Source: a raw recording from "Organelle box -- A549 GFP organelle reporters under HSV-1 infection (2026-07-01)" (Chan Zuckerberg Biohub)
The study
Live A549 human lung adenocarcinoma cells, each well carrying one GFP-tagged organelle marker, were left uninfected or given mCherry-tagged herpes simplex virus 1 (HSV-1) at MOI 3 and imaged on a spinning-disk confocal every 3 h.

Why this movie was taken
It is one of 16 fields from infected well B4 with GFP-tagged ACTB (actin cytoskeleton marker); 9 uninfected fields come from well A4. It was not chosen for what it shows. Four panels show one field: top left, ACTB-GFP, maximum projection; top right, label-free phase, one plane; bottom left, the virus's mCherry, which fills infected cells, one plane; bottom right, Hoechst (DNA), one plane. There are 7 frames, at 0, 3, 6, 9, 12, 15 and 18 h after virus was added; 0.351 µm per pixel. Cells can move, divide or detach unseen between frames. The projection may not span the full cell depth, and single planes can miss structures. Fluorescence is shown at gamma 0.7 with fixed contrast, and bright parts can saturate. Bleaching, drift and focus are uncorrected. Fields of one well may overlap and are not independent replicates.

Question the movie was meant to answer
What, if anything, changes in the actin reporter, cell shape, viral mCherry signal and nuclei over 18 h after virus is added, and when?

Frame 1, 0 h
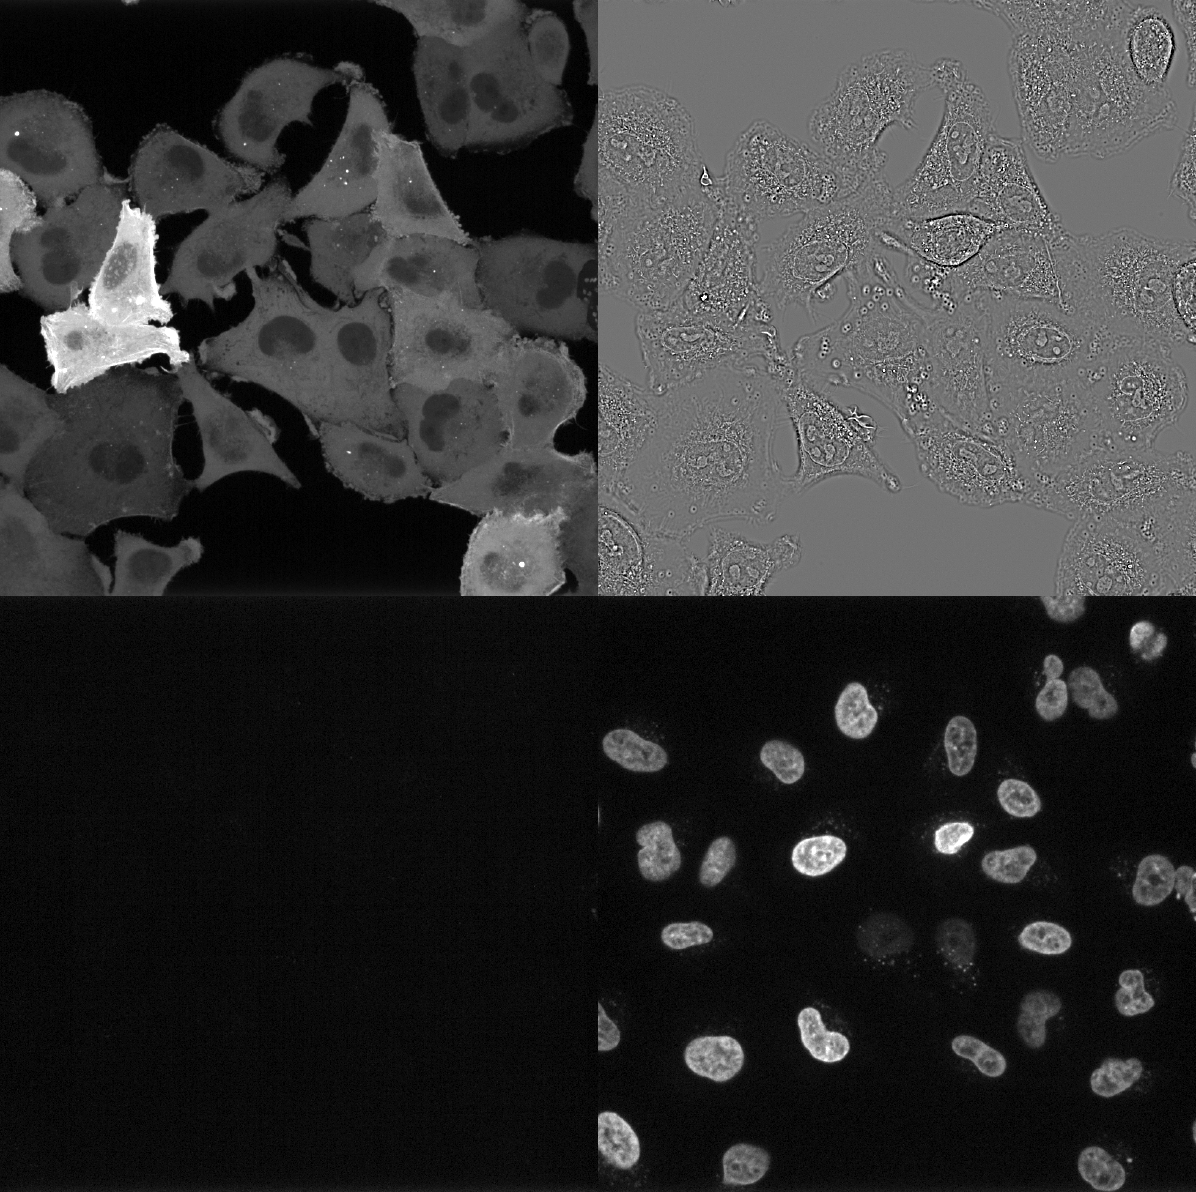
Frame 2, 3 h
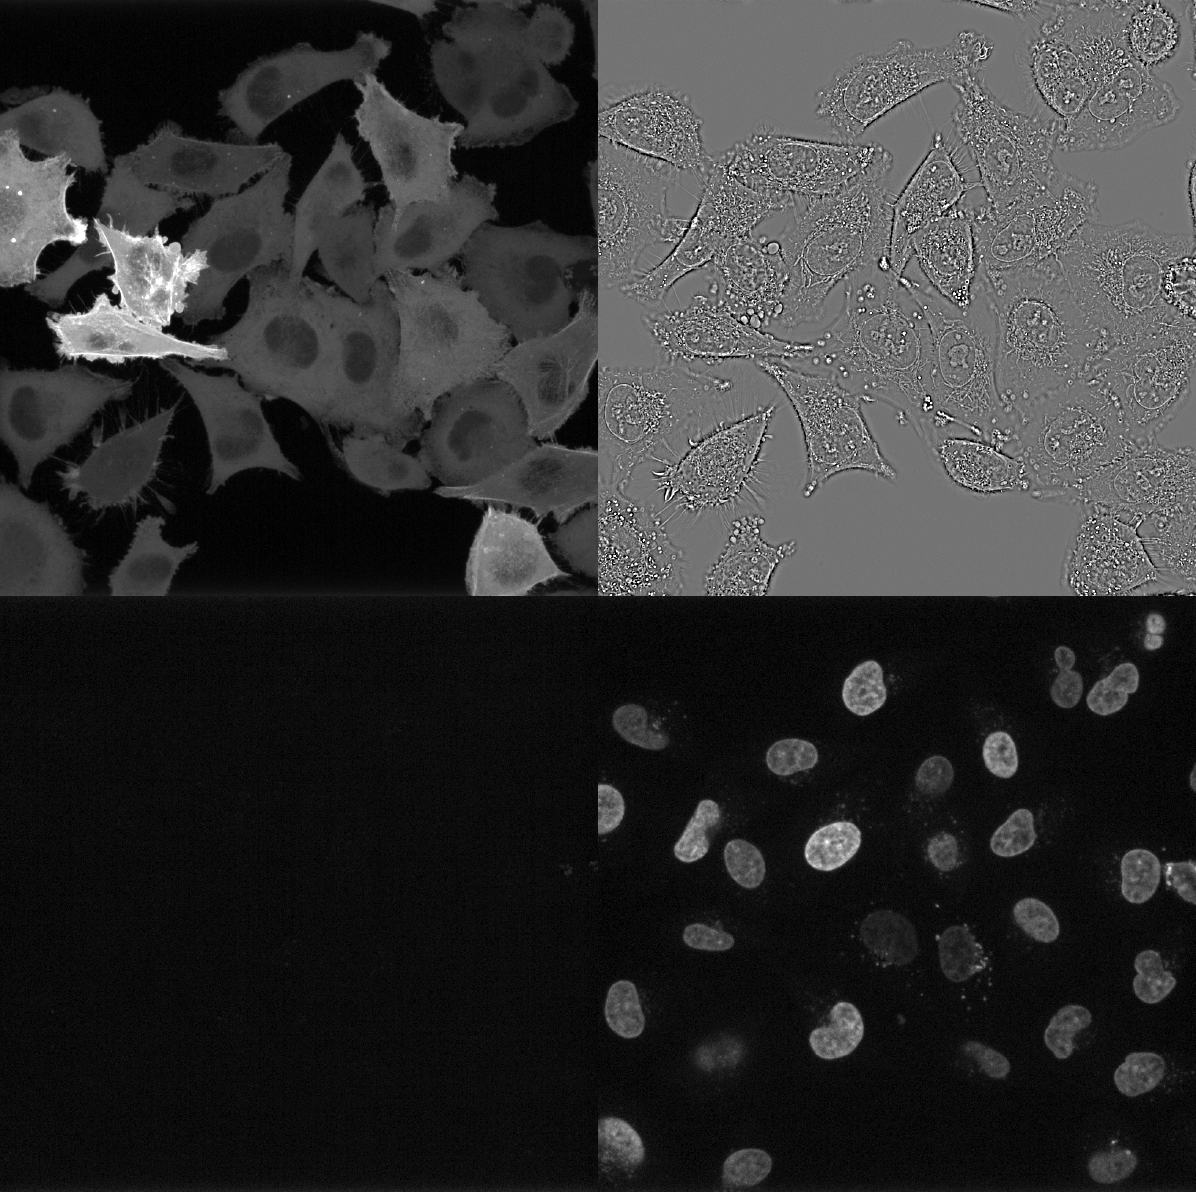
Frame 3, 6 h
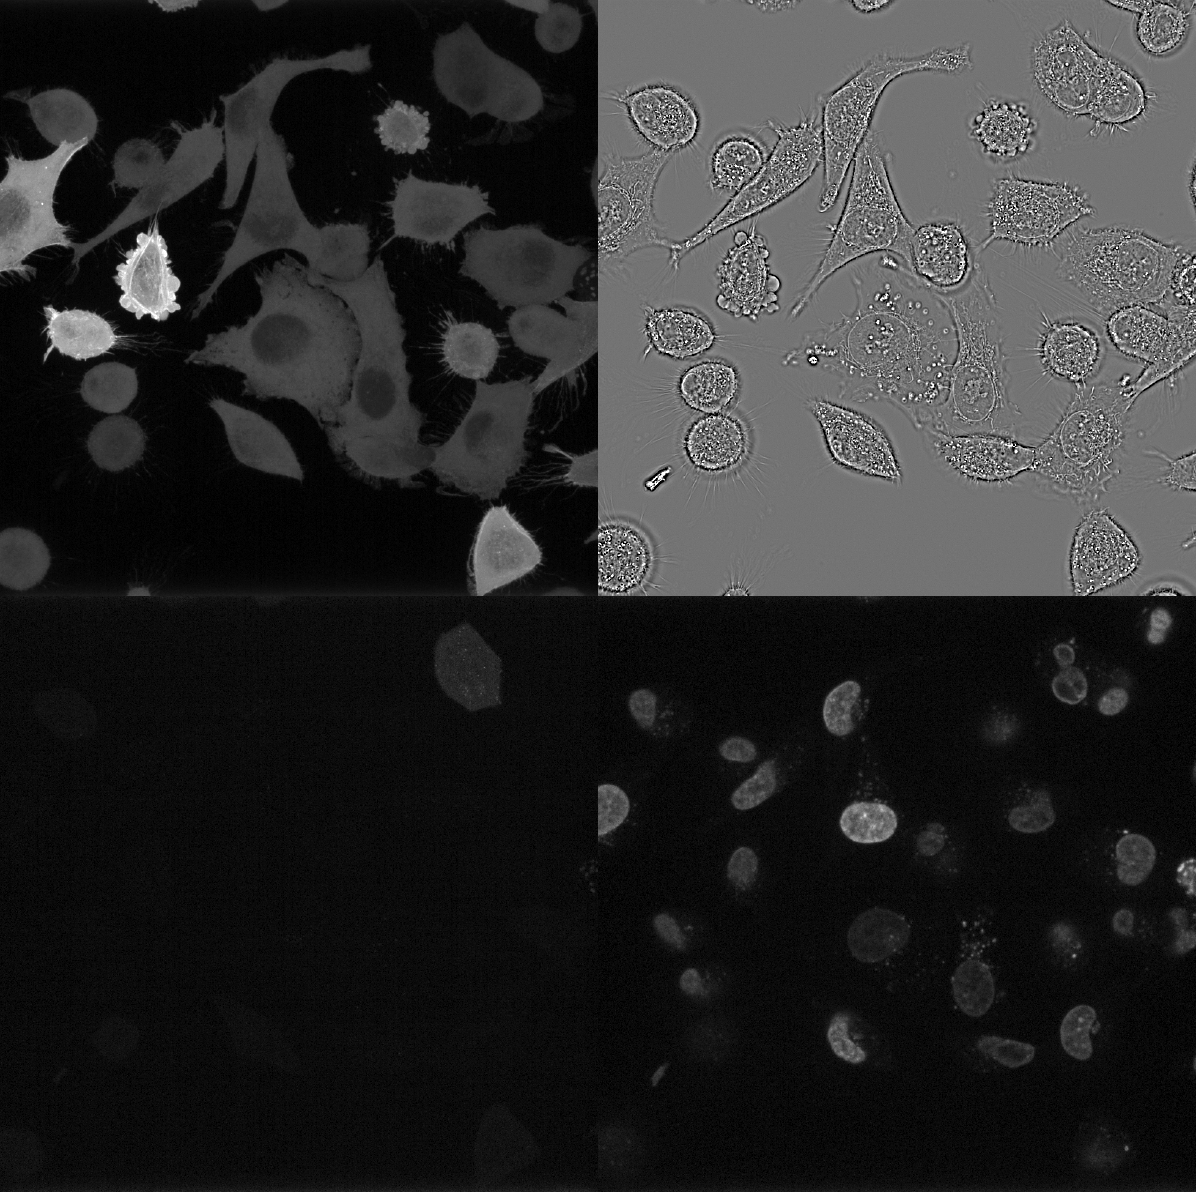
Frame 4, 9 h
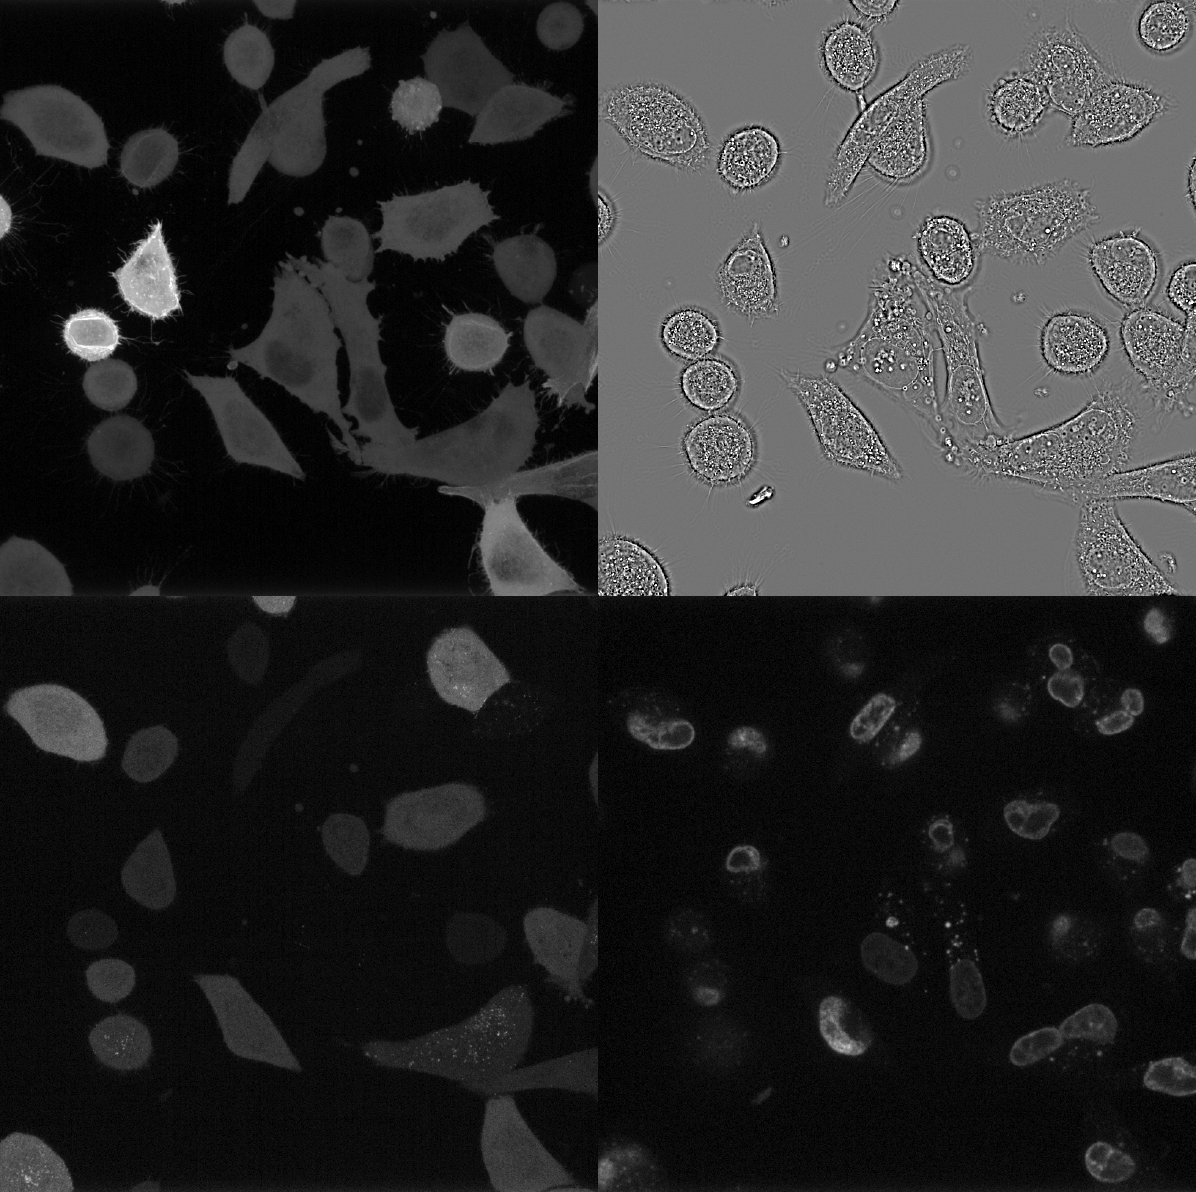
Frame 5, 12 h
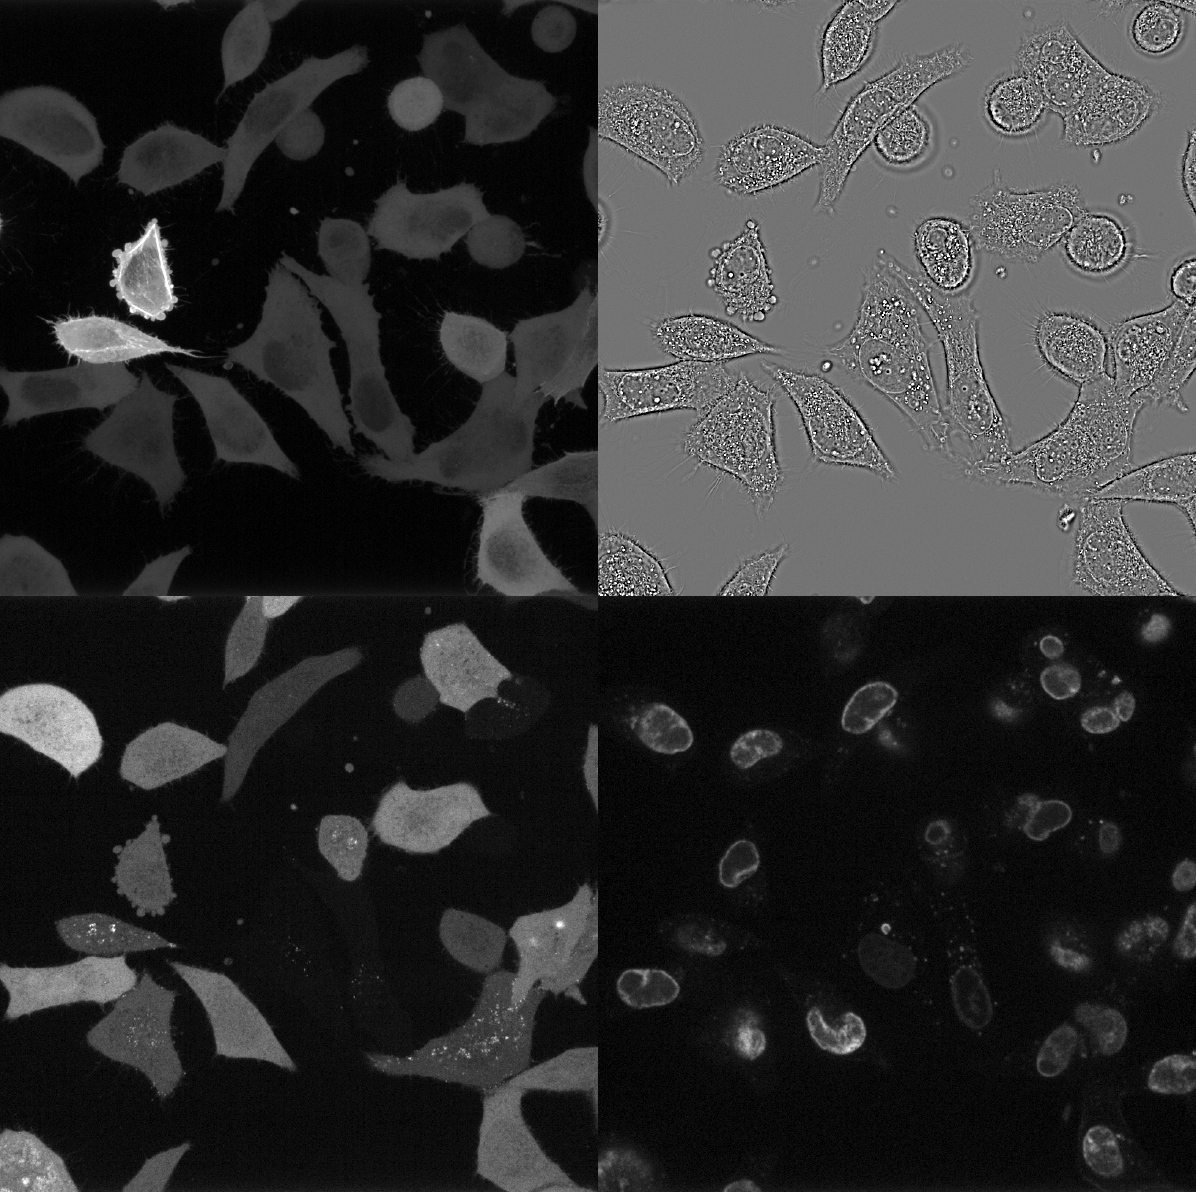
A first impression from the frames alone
An early wave of contraction precedes detectable reporter and partly reverses while infection advances. Seen: cells retract at 3 h and many are round or spindle-shaped at 6 h, when only one cell is clearly mCherry-positive. The three rounded neighbours then re-spread between 9 and 12 h while their mCherry rises. From the notes: footprint falls from 68% to 38% by 6 h and 34% by 9 h, and is still about 36% at 18 h, while uninfected fields keep spreading. Individual recovery is therefore offset by other cells contracting. Known: HSV-1 can engage Rho-family GTPase signalling early in other epithelial cells. Inference: a transient signal from entry, incoming virion proteins or immediate-early genes may drive the contraction, separately from the late cytopathic effect. An inoculum or well effect remains possible.

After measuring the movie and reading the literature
Herpes-infected cells shrink early; a few re-spread
Within six to nine hours of adding herpes simplex virus, lung cancer cells in one infected well pulled in, most before their infection marker could be seen, and a minority later flattened out again while the marker usually kept brightening.

What cannot be tested comes first: there is no mock or UV-inactivated inoculum, inhibitor, Rho sensor or second infected well. Virus dependence is inferred and mechanism is untested.

The contraction is real. GFP-covered area falls in 4 of 4 infected fields and rises in 2 of 2 uninfected ones. In the main field it goes from 68% at 0 h to 38% at 6 h and 34% at 9 h, as the first reader said. Relative loss is 47-58% by GFP but 27-39% by the phase mask, so its size depends on the channel. The earlier start at 3 h is weak: 1-8 points in GFP and almost none in phase. Most loss falls at 3-6 h, when infected fields vacate 24.5-27.4% of the field against 0.8-1.9% in controls. Retraction fibres mark former edges.

Contraction usually comes before visible mCherry: 26 of 39 compact cells at 6 h are at background. But 40 of 49 larger cells are too, so compact cells are if anything ahead in infection. The reporter's promoter and maturation time are unrecorded, so viral gene expression may already have begun.

The reversal is real for a minority. All three named cells re-spread by 12 h while mCherry rises; cell A goes from 319 µm² at 6 h to 1067 at 15 h, but cell B rounds again to 353 by 15 h. Across fields, 6 of 38 matched compact cells enlarge more than 1.5-fold at 9-12 h, and 9 of 30 at 12-15 h; mCherry rises in 14 of these 15 events. Compact cells can mostly only enlarge, so selection inflates this. Among all matched cells, changes go from 5 up and 14 down at 6-9 h to 8 up and 2 down at 9-12 h. Matching is automated over 3 h gaps. Net field recovery exceeds 2 points in only two of four fields, so a population wave that reverses overstates it.

Maximum projection, thresholding and 3 h sampling could alter the size and timing of the effect, and could hide identity swaps, but not the opposite direction in controls.

The likeliest cause is virus acting before its reporter is visible. Ordinary cytopathic rounding plus later shape fluctuation explains most of it. An inoculum or well effect remains open; one late-reporting cell that stays large argues against it only weakly, and a cell that stays round with little mCherry does not fit a simple link to reporter level.

Nearest known are vaccinia's early contraction and re-spreading (PMC5425256) and HSV-1 rounding staged by reporters (PMC7948757). What is left is partial re-spreading of some HSV-1-infected cells, seen in one well.

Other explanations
1. Ordinary HSV-1 cytopathic rounding seen ahead of a slow reporter, with shape fluctuation afterwards (0.55; overlaps with the main explanation). For: rounding is known; compact cells are more often mCherry-positive than spread ones (13/39 against 9/49); re-spreaders are a minority. Against: the direction of shape change reverses from 6-9 h to 9-15 h.
2. Inoculum, medium or well effect (0.2). For: one infected well against one uninfected well, no mock inoculum described, near-synchronous loss. Against: main loss at 3-6 h rather than at once; in the main field a late-reporting central cell stays large (1434, 1147, 1245 µm² at 6, 9, 12 h, mCherry 0.5, 0.3, 3.0) - one measured cell, so weak.
3. Paracrine or bystander effect (below 0.1). 99-100% of GFP-covered area is above the low mCherry cut at 18 h, so few cells stayed uninfected; secondary infection is not excluded.
4. Focus, drift, bleaching or projection artefact as the whole effect (0.03). Projection and threshold could change the size of the loss, not its direction.
5. Replacement by incoming cells (below 0.1 for A and C; open for automated matches, 3 h apart).
6. Mitotic rounding (below 0.05). No condensed chromosomes seen in the rounded column, though its nuclei are out of plane.

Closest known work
Nearest: PMC5425256 (passages opened): vaccinia contracts and blebs HeLa cells, maximal about 3 h 40 min after infection, then cells re-spread; F11 and RhoC-ROCK. Same: early contraction then re-spreading during infection. Differs: poxvirus, defined gene, dense imaging and a deletion mutant.

PMC7948757 (passages opened): HSV-1 eYFP-ICP0/gC-mCherry in HFF cells; cells usually start rounding at stage 3, when gC-mCherry appears, and are round at stage 4; stress-fibre changes begin at stage 2. Same: HSV-1 rounding with a reporter. Differs: rounding at or after a late reporter; no recovery in the passages read.

PMC5850386 (review passages opened): early HSV-1 Rac1/Cdc42 signalling (disputed in keratinocytes), gD and Cdc42/RhoA, myosin IIA, pseudorabies US3 and RhoA. Candidate mechanisms only.

PMC10385634 (passages opened): ICP4/Rap1b, stress fibres, lamellipodia and filopodia in corneal epithelial cells. No contraction with recovery in the passages read.

PMC13431605 (abstract only): HSV-1 US3 drives F-actin remodelling.

Left as new: partial re-spreading of a minority of HSV-1-infected A549 cells while reporter rises; not found in the openly licensed papers searched.

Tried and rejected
Bleaching or threshold artefact: GFP thresholds of 20-35 agree and phase agrees in direction. Drift: small. Field-wide reversal: rejected; net recovery exceeds 2 points in only 2 of 4 fields. Area against mCherry at 6 h: Spearman rho 0.01, -0.28, -0.36, -0.13, only B13 p=0.03, hinting that smaller cells are brighter, which goes against contraction being separate from infection progress. Automatic roundness counts: undercount, not used. Automated positives in a check (7/28, 10/38, 6/37, 11/38) include border objects beside a bright bottom edge; replaced by border-cleared counts in a check. Corrected from my first version: Hoechst fall is 18-26%, not 18-30%; the central-cell argument rests on one cleanly measured cell.

